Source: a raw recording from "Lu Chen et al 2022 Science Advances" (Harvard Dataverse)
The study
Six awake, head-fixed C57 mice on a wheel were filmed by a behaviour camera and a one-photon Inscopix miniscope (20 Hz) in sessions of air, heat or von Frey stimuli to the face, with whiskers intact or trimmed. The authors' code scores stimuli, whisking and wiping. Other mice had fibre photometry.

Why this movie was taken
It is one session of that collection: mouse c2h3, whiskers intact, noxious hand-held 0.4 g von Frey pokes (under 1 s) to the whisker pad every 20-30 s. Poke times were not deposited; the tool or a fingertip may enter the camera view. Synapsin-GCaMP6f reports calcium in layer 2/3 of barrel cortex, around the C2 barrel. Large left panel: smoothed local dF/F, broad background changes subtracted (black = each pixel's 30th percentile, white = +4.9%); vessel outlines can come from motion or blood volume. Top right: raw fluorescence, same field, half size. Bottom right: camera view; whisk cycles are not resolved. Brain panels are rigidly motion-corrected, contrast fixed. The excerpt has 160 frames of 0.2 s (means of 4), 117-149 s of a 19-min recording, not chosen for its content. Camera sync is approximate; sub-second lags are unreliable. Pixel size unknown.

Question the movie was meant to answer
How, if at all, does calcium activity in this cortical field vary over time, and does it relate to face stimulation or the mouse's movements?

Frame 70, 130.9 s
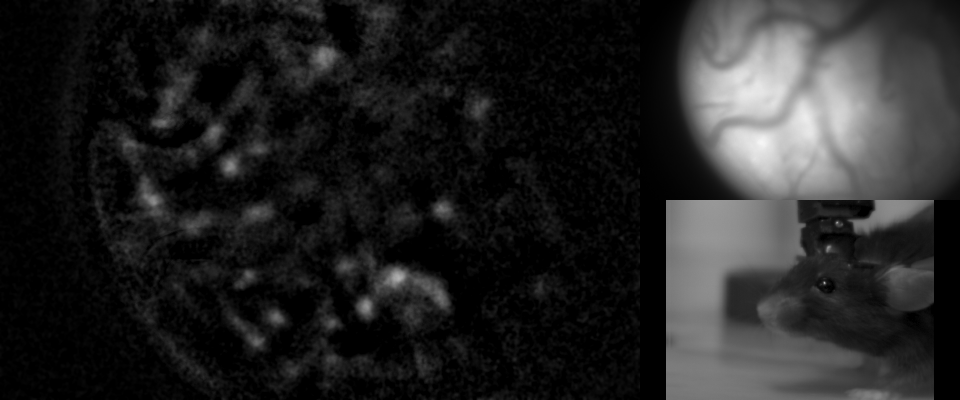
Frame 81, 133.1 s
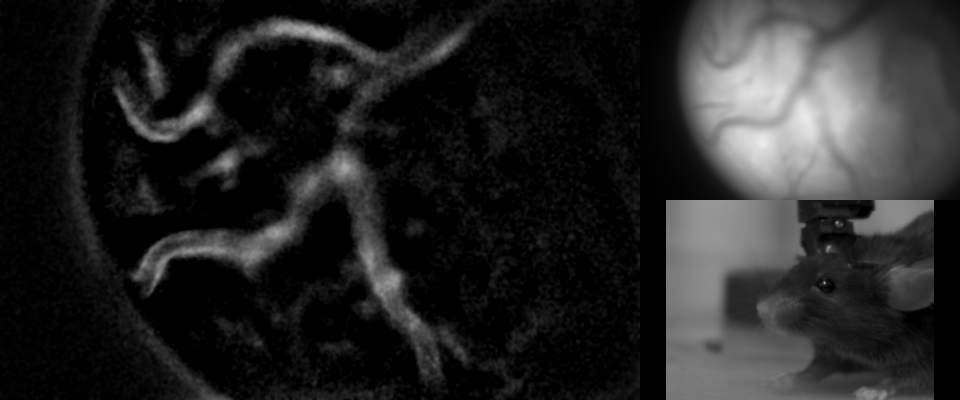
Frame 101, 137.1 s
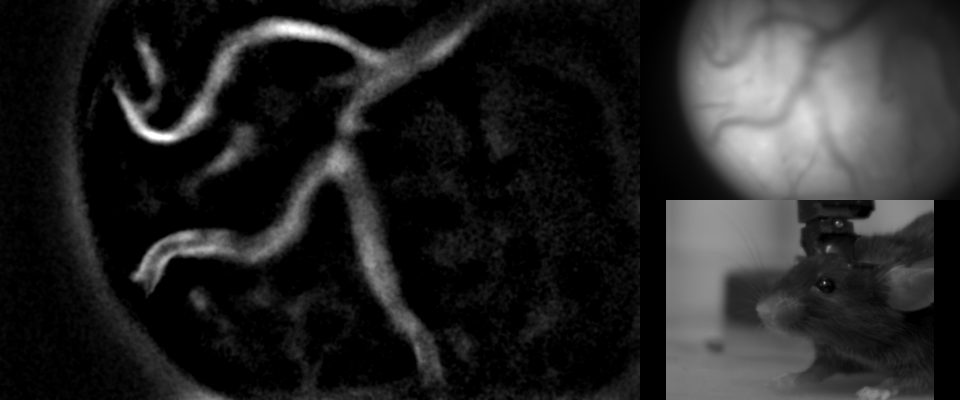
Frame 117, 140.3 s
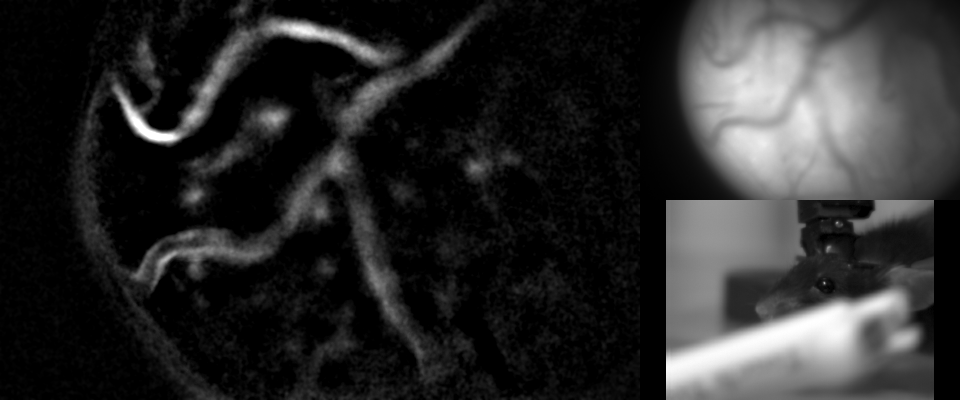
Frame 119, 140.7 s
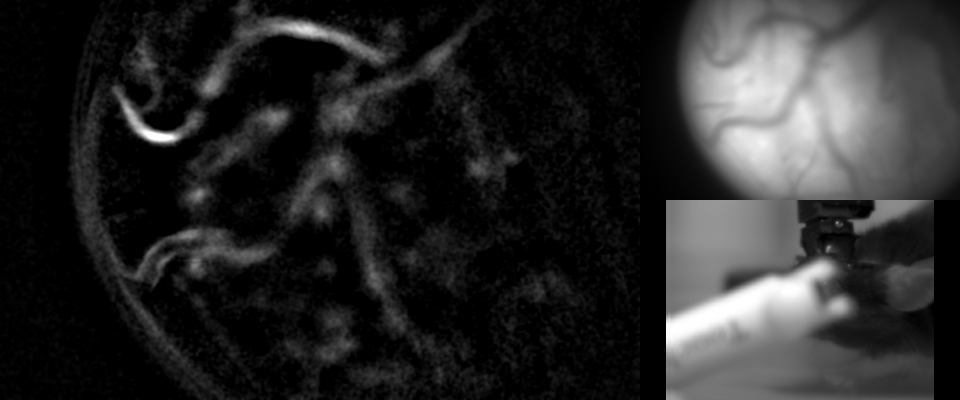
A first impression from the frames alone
The upper-left loop lags the trunk in both directions. Frames: during recovery the hook is still dark at 129.7-130.9 s when the trunk has already faded to neutral. During filling the hook is still bright at 140.7-141.6 s when the trunk and lower branch have faded or turned dark. The arch is also among the last parts to lose darkness at 145.6 s. A larger amplitude or a different zero level could explain one direction but not both, so this looks like a real delay of very roughly a second. Opposite signs at the same moment also argue against one uniform focus or brightness change. Inference: the loop and trunk may be different vessel types (artery versus draining vein) or separate territories with their own timing.

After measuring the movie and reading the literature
The bright vessel loop shows no one-second lag
A looped surface vessel in one mouse's cortex seemed to change about a second after the main vessel, but unclipped measurements over the whole excerpt show no steady delay of that size; the loop differs in how strongly it changes and by an extra local signal whose cause is unknown.

First, what came out against me: I had explained the loop's apparent delay by slow drift, and drift does not explain it well. The vessel classes and the full 19 minutes, which a firm answer needs, could not be examined.

The movie shows a vessel tree on barrel cortex that darkens and brightens against glowing tissue. The first reader saw the upper-left loop still dark when the trunk had faded, and later still bright when the trunk had gone, and inferred a delay of about a second. The displayed levels are as described.

The panel hides values below each pixel's 30th percentile, so I rebuilt the signal without clipping. One component with one sign across the tree carries 61% of the variance. Behind trunk, lower or left branch the loop's fitted lag is 0.00-0.10 s in 9 of 9 fits, and an injected second is recovered. Changing the background size leaves all 36 unclipped loop and arch lags between -0.05 and 0.15 s; with clipping, one of 36 gives a spurious-looking 2.35 s. Over 13 limbs the loop is more than 0.2 s later than the lower branch in none. It is at least 0.5 s later than the trunk in two, where the trunk runs ahead of every branch. On both limbs that prompted the claim the loop is earlier than the trunk, and at frame 140 the displayed order reverses. A contrast measure puts the loop 0.35 s ahead of the trunk, so absolute lags are uncertain by a few tenths.

The loop and arch do swing more, and the loop carries an extra signal that is negative in one window and positive in the other. A forced one-second lag reduces those two window errors but fits the whole trace far worse (R2 0.32 against 0.69). Drift lowers held-out prediction against the trunk. The extra signal's cause is untested; local motion, focus and nearby cells are candidates.

Delays of 0.8 s or more occur in 0 of 28 vessel tiles here and 0 of 81 in three other mice, but in 3 of 26 in c2h5, with mixed signs and weak signal.

Processing matters. Percentile clipping and background subtraction could create the look of a delay between vessels of unequal range; 0.2 s averaging limits timing to tenths of a second; a 32 s excerpt holds only 13 limbs, all one animal.

Behaviour-linked pial dilation of unequal size is known. Whether the vessel signal here is dilation or focus is not settled: sharpness and vessel contrast cannot be separated. The source paper could not be read.

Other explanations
1. Consistent true delay of about 1 s in the hook (vessel class or territory): about 3%. For: displayed signs in two windows, smaller window errors with a forced 1 s lag, 2 of 13 limbs >=0.5 s after trunk. Against: R2 0.32-0.37 against 0.64-0.79 at zero lag, 0 of 13 limbs >0.2 s after the lower branch, reversed order at frame 140.
2. A delay that varies between episodes: about 10%. For: limb scatter against trunk from -0.36 to +0.86 s. Against: the positive cases are cases of an early trunk. Needs the full 19-min recording; cannot be run here.
3. Small real delay of about 0.1 s in the arch: about 35%. For: median +0.11 s against trunk and +0.10 s against lower. Against: half a frame, sign flips against trunk in the contrast measure, opposite lags on the two walls.
4. Hook leading the trunk by about 0.35 s: about 10%. Contrast measure only.
5. Entire vessel signal from frame motion or focus rather than vessel calibre or blood volume: about 15-20%, not settled. Against: r with field-edge position -0.22 to 0.22, with global F -0.22 to 0. But the sharpness index tracks the vessel traces (r -0.90 to -0.98); vessel contrast is itself part of that index, so it cannot separate focus from dilation. All five movies show vessel darkening after camera motion (r -0.58 to -0.88 at 1.4-2.8 s, lag chosen by scanning).

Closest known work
Nearest opened: PMC4181491 (full abstract; Gao and Drew). Awake mouse somatosensory cortex: all pial vessels dilate in locomotion, arteries quickly (19.7%), veins more slowly and less (6.6%). Same: shared behaviour-linked pial change of unequal size. Differs: two-photon diameters with known vessel class; class timing is reported there, not resolved here.
PMC11931294 (passages): locomotion HbT time to peak 3.13 (artery), 3.19 (vein), 3.22 s (draining vein), with a warning that peak size confounds timing. Same: near-equal times, unequal size. Differs: spectroscopy, many trials.
PMC7556878 (passages): pial and penetrating arterioles dilate 0.59 s after locomotion onset. No branch comparison.
PMC7481125 (abstract only): retrograde dilation along pial arteries; a lead only.
PMC7693336 (opened, no matching passage): not used.
Left as new: nothing positive.

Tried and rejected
Slow drift as the full explanation: tested and largely rejected. Off-centre hand-drawn centre/flank ratio, replaced by recentred contrast and unclipped local dF/F. Event extrema and cross-correlation: order depends on the flank. Per-pixel lag map: opposite lags on opposite walls, not read as propagation. Field-edge position, global brightness and camera motion as same-time drivers: weak. Upper-right trunk line poorly centred, not used. Not possible here: artery/vein identity, lag over 19 min, full-rate data.

